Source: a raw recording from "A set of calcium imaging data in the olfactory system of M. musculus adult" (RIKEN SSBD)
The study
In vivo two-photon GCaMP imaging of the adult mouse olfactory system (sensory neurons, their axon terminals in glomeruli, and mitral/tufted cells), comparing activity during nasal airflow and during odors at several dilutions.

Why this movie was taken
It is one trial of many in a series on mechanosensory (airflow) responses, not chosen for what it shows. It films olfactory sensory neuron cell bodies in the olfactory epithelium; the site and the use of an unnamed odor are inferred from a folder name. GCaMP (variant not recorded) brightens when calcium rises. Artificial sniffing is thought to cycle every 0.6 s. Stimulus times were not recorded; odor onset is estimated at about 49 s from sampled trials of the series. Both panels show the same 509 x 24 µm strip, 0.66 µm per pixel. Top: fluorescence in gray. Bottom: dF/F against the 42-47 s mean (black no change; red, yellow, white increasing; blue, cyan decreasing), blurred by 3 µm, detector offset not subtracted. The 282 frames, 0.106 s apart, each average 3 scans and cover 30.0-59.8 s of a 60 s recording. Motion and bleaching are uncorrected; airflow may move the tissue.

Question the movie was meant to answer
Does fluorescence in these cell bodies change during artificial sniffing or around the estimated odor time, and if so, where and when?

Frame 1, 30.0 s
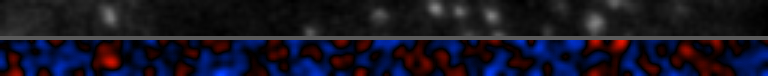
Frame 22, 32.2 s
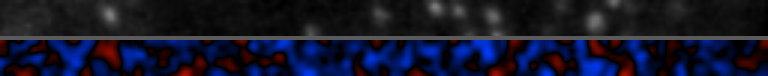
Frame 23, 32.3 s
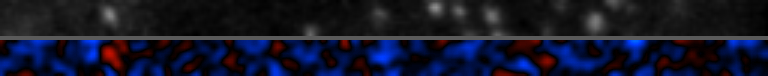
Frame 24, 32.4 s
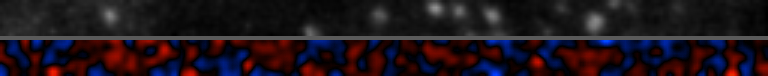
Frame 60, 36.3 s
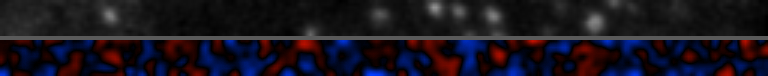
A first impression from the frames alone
The strongest later responder begins with a slight excess that fades alone over about ten seconds of airflow. Seen: this soma is about 15% above its 42-47 s level until about 34 s, falls to 6-8% and is within noise from 41 s, while surrounding epithelium and other somata do not follow. The excess is gone before the reference window starts. It is the same cell that later gives the largest response. Inference: it may be recovering from an earlier stimulus (before 30 s), such as airflow onset, which would make this a cell that senses both airflow and odor with an adapting mechanical response. Residual calcium from an earlier odor trial or a very local focus change are alternatives. In other work some odorant receptors also respond to mechanical stimuli, so the possibility is plausible and bears directly on the series' purpose.

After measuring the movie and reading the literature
One nerve cell dims before the odor, once
In one of four repeat recordings, one smell-sensing nerve cell starts about 14% brighter than its resting level and fades over about ten seconds while its neighbours do not; the cause is unknown, and nothing shows that it is a response to airflow.

The needed test cannot be run: the 0-30 s of this trial are not shown, and no stimulus times or airflow-off trials exist. The cause is therefore untested.

What is seen is firm but single. In 1 of 4 trials one olfactory neuron's cell body is about 14% above its 42-47 s level from 30 to 34 s, about 7% until about 40 s, and at zero afterwards. It is the only one of 48 soma-trials with a pre-odor excursion above 10%; smaller excursions of 6-9% of both signs occur in eight others. The difference image is a pure gain of the cell's own shape, explaining 95% of the change, with no shift and no change of width. The neighbours do not follow, apart from 1.6% in the ring. Bleaching, noise and display processing do not explain it. Averaging and smoothing act on the whole frame, but the excerpt does hide the onset.

The proposed adapting airflow response is not supported. The same cell, found in all three other trials with its odor response intact, shows 4.4, 1.0 and 1.1%. Equal airflow timing is an assumption. Its sniff-frequency ripple is weak and does not change with the excess; epithelium without bright somata ripples about as much, most simply by tissue motion (inference).

Carry-over from an earlier odor trial has the right size. With measured decays, the delay that gives this cell 13% would leave soma I with 8.8%; I shows 0.6 ± 0.8%. Carry-over fails unless decay at low calcium differs between cells.

A local focus change remains possible at about 15%. Only one plane was imaged, blur alone fits 63% of the change, most somata in this trial are a few percent brighter than in the others, and other somata drift by 5-9%.

What remains is a calcium rise of unknown origin, most likely spontaneous firing (about 50%). That rests mainly on published basal activity of these neurons, because the movies give little support: no other pre-odor event exceeds 10%, and the one isolated later rise, in cell G of trial 58, is partly movement and falls in the odor period. The shape of the decay is also undecided between a line and two steps.

The nearest paper opened, PMC13116878, already describes basal and airflow-evoked activity of these neurons at the glomerular level. Only one unrepeated example in one soma is left as new. The probable source, Iwata and colleagues 2017, was not readable, so whether it plots this is unknown. The practical point is modest: in one of 48 baselines, a cell sat 14% above its later reference.

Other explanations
1. Adapting mechanical response to airflow onset, about 8%. For: airflow is thought to be on; OSN mechanosensitivity is reported (cited). Against: 0 of 3 repeats, although equal airflow timing is assumed, not recorded; A's sniff-band modulation is 1.2-3.0%, roughly one to three times noise, and in trial 60 is 2.7, 2.3 and 3.0% before, during and after the fall, similar to epithelium without bright somata, 2.0-3.0%.
2. Carry-over from an earlier odor trial, about 5%. For: right size; A ends trials near +150% with tau about 15 s, and a 26 s delay before t = 30 s would give A +13.3%. Against: the same delay gives soma I +8.8%, observed +0.6 ± 0.8%; A shows about 1% in 58 and 59. Assumes that decay at low calcium is like that at high calcium.
3. Local axial drift, about 15%. For: one plane cannot exclude it; blur alone fits 63%; most somata in 60 have a baseline 2-11% above the four-trial mean (A 1%, J -2%), so plane or gain differed slightly; other somata change by 5-9%. Against: gain alone fits 95%, width constant, neighbours do not follow.
4. Stray odor or another unfilmed stimulus, about 12%: not testable; D and I, which answer the later odor, do not rise.
5. Bleaching, noise or display artefact: excluded as sole cause by cell specificity and by 15 block standard errors.

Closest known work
Nearest opened: PMC13116878 (passages). Same: OSN basal activity, endogenous and airflow-evoked, varying with receptor; about 50% of glomeruli airflow-responsive (cited from earlier work). Differs: bulb glomeruli in awake mice. Left as new: only one unrepeated single-soma fade.
PMC7378796 (passages): OSN input locks to sniffing without odor; differs: bulb, phase locking, no slow fade.
PMC7335155 (passages): in vivo two-photon imaging of OSN somata; differs: odor mixtures; no single-trial baseline events in the passages read.
PMC12506969 (passages): airflow detection by the olfactory system; differs: behavior and interneurons.
PMC9259621 (passages): spontaneous and evoked OSN firing; differs: protein expression.
PMC4299258 and PMC2227320: tried, not in the collection; known only through citations.

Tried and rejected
Gain, shift and blur regression: gain for A in 60; mixed for the smaller drifts elsewhere. Sniff-frequency test: about 1.67 Hz ripple in the ROIs tested, including epithelium without bright somata, so not evidence that A senses airflow. Free-asymptote exponential: offset at its bound, so its 14.8 s tau is not used. Positive control: the same traces show A's odor response, 234-249%, in 4 of 4 trials. Cell G as proof of spontaneous events: weakened by its shift component and odor-period timing. Processing: 3-scan averaging, light smoothing, gamma (undone approximately), 8-bit depth and fixed contrast act over the whole frame and cannot make a fade in one unsaturated soma (inference); the gray panel shows it without the dF/F reference, but percentages depend on that reference and on the unsubtracted detector offset. The excerpt start at 30 s hides the onset and makes any earlier event look like an initial excess. No searches left at a check.

